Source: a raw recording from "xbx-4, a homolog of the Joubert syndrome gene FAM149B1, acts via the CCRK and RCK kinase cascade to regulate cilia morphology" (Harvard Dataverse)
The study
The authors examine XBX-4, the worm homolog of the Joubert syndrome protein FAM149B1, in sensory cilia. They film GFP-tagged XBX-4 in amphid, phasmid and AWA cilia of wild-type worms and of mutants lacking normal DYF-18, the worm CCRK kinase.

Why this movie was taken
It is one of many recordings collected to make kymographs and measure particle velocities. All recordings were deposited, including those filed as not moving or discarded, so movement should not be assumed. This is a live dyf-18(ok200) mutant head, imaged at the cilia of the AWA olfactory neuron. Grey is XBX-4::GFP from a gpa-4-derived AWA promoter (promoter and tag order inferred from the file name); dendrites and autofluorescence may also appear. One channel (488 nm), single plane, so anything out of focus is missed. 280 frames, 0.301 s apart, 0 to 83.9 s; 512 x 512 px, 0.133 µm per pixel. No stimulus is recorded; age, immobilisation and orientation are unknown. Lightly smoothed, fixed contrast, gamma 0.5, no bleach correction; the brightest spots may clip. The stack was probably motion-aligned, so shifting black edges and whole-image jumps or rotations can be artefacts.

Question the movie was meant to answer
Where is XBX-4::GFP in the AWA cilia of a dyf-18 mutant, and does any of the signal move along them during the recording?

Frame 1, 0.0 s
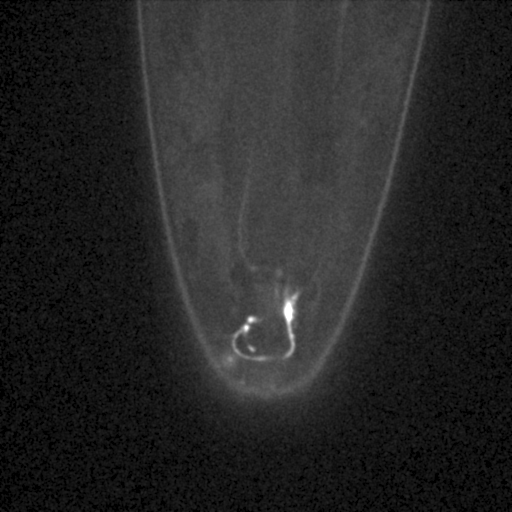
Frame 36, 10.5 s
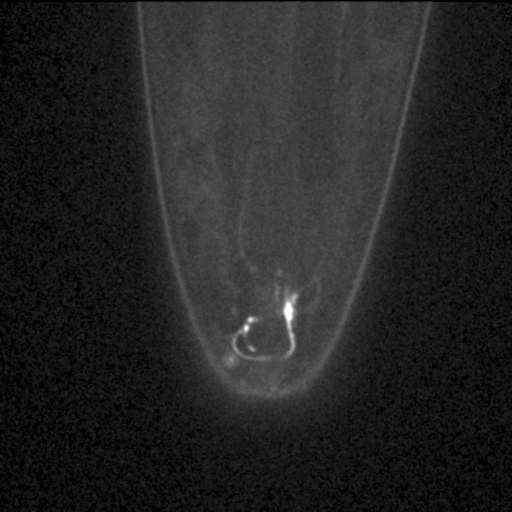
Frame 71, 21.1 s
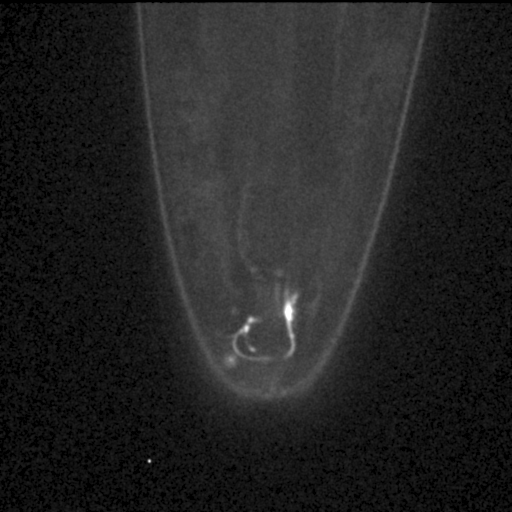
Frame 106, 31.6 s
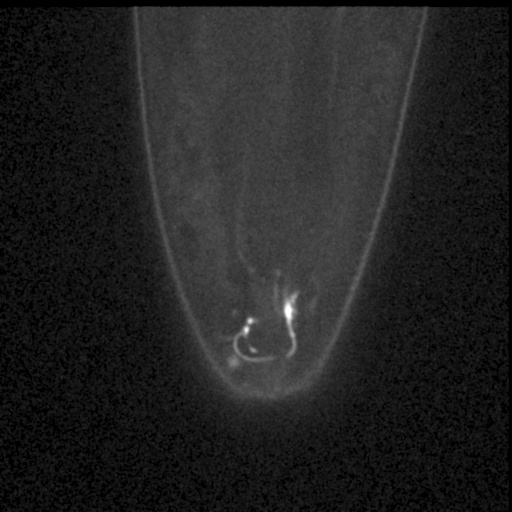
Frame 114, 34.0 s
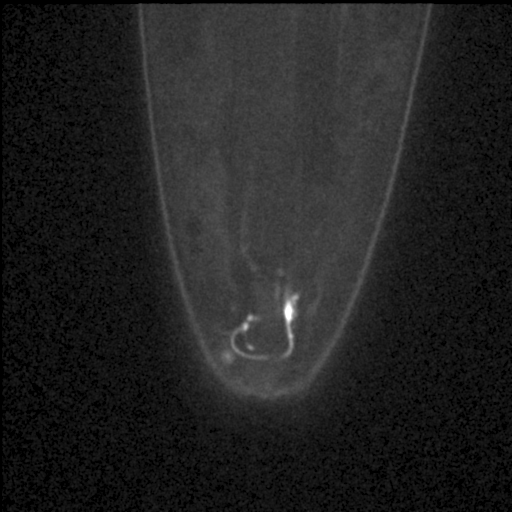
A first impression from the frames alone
XBX-4 moves outward in slow packets, with no comparably bright return traffic. Seen in frames: discrete XBX-4::GFP packets leave the swelling (clearest near 10, 20 and 70 s), pass through the limb, go round the arc and merge with the lower bead, at about 0.3-0.45 µm/s. No similarly bright packet was seen coming back. Established knowledge: IFT normally runs both ways, and kinesin-II alone is reported at about 0.5 µm/s in worm cilia, slower than when OSM-3 contributes. Inference: XBX-4 may ride outward on kinesin-II-driven trains and then come off, returning by diffusion or in small dim units. Without DYF-18, OSM-3 might also fail to take over distally. Foreshortening of a tilted cilium, or an animal in poor condition, could equally lower the speed. Another dyf-18 recording was noted at about 1 µm/s, so the slow speed is not established as the mutant phenotype.

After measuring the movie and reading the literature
Cilia protein packets move outward in one mutant
In one mutant worm's smell-sensing cilium, all seven clearly tracked clumps of the protein XBX-4 moved outward at about 0.4 micrometres per second and none came back; one normal worm also showed only outward clumps, at about 0.76, but dim or fast return clumps could have been missed.

AWA is an olfactory neuron whose branched cilium is reshaped when the CCRK kinase DYF-18 is lost; XBX-4 regulates that kinase. The question is whether XBX-4 travels along the cilium in this mutant, and which way.

First, what could not be tested: the motor, the link to IFT trains, release at the tip, and tilt. These one-colour, single-plane movies cannot show them, and only one dyf-18 and one wild-type movie gave clear speeds with known polarity.

In this dyf-18 movie the bright traffic is one way. Packets leave the swelling, pass down the limb, cross the dim stretch and continue round the arc. All seven track segments above threshold are outward, at 0.44 um/s in the limb and 0.41 in the arc, and the pattern reappears beyond the gap after 12.9 s. Outward power exceeds inward about fivefold, far outside shuffled data. A process joining the swelling suggests that it is the base.

The negative half is weaker. Returns at 0.4 um/s would be seen at 15% of local brightness, but at 1.1 um/s they need 20% in the arc and 30% in the limb. Slow inward power in the limb exceeds noise without explanation, and several lag tests in dense regions were uninformative or pointed inward. The event near 70 s coincides with a focal shift, and merging with the bead was not tested.

Wild-type movie 054 gives four outward tracks and no inward ones, at 0.76 um/s, by a thin margin. Its side branch is less biased and another arc unbiased; wild type 052 shows no bias. Loss of DYF-18 is therefore not needed for the one-way look. In dyf-18 044 two tracks moved at about 0.74 um/s with uncertain polarity, so the slow speed belongs to this recording and not yet to the genotype.

Could processing have made this? The movies were smoothed, aligned and clipped; I also averaged five pixels across the path, detrended and smoothed in time. Wild-type frames average three exposures. None of this favours a direction, but it hides fast or dim packets, which injections confirm. Projection of a tilted cilium lowers speeds.

The best explanation is carriage outward on IFT trains: 0.76 matches published anterograde IFT (0.75-0.79), and 0.41 lies below the 0.55 reported without OSM-3 (PMC3112216). OSM-3 failure is only a suggestion; titles cited in a check show that this kinase pathway was already linked to kinesin-2 speed. The authors measured XBX-4 velocities in these cilia, but their paper was unavailable. What may be new is only the scarcity of bright returns, in one mutant and one wild-type movie. An IFT-B marker imaged identically in AWA would decide it.

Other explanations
1. Returns are as frequent but dimmer or faster and were missed: retrograde IFT in other worm cilia runs at 1.1-1.35 um/s with similar counts, and detection at 1.1 um/s needs 15-30% contrast. Against: no back-power peak near 1.1 um/s, though 12 injected packets at 5% barely change that measure. 0.55.
2. Foreshortening lowers the speed. For: the gap is dim, so the cilium probably leaves the plane; no tilt correction possible. Against as full cause: similar speed in limb, gap and arc (0.35-0.44). 0.15.
3. Cold, anaesthetised or unhealthy animal: not testable. 0.3.
4. Reversed polarity (beads are the base): a process from the body joins the swelling side. 0.07.
5. Alignment or drift artefact: packets move while beads and other fixed structures stay still on the same kymograph, along differently oriented segments. <0.02.
6. Membrane or cytoplasmic flow: discrete packets at similar speed argue against; not directly tested. 0.07.
The first three can coexist with outward carriage.

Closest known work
Nearest opened: PMC3112216, IFT speeds in other worm cilia: anterograde 0.75-0.79 middle / about 1.2 distal, retrograde 1.1-1.35, 0.55 in osm-3. Same kind of movement; different proteins and cells, and both directions seen. Left as possibly new: no bright returns for XBX-4 in AWA, in one dyf-18 and one wild-type movie.
PMC8692433 (source; tried, not available): velocities of the same protein and genotypes, per the record.
PMC9391949 (opened): dyf-18(ok200) AWA shape; AWA lacks clear middle/distal segments; its references include Burghoorn 2007 ('...DYF-5 affects docking and undocking of kinesin-2 motors and reduces their speed') and Yi 2018 (MAK and CCRK regulate kinesin-2 motility), neither read. No XBX-4 movement.
PMC11593760 (opened): OSM-6 IFT measured in the AWA stalk; no XBX-4 in passages read.
PMC5662288 (abstract only): algal kinesin-II detaches at the tip and diffuses: precedent for riding outward only.
PMC13126320 (opened): xbx-4 behaviour; no transport in passages read.

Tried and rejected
First batch on other movies failed on box order, redone (15). The line-shear scan (10) gave NaN at high speeds; its 'peak -1.6' is an artefact. Lag correlations in the dense arc failed or pointed the other way (11-15, 13-16, 14-17 um), as did wild type 054 at 2-3.8 um and three of four 044 arc pairs (32). Injection recovery fell to 5/8 at 30% in 054 (33), cause not found. Main dendrite movement was not resolved (32). 044 beyond the bead has one-way power near 1.45 um/s (20) but may be dendrite. PMC1855053 is an unrelated paper (30); PMC6482063 and PMC12020746 were unavailable (31, 36).

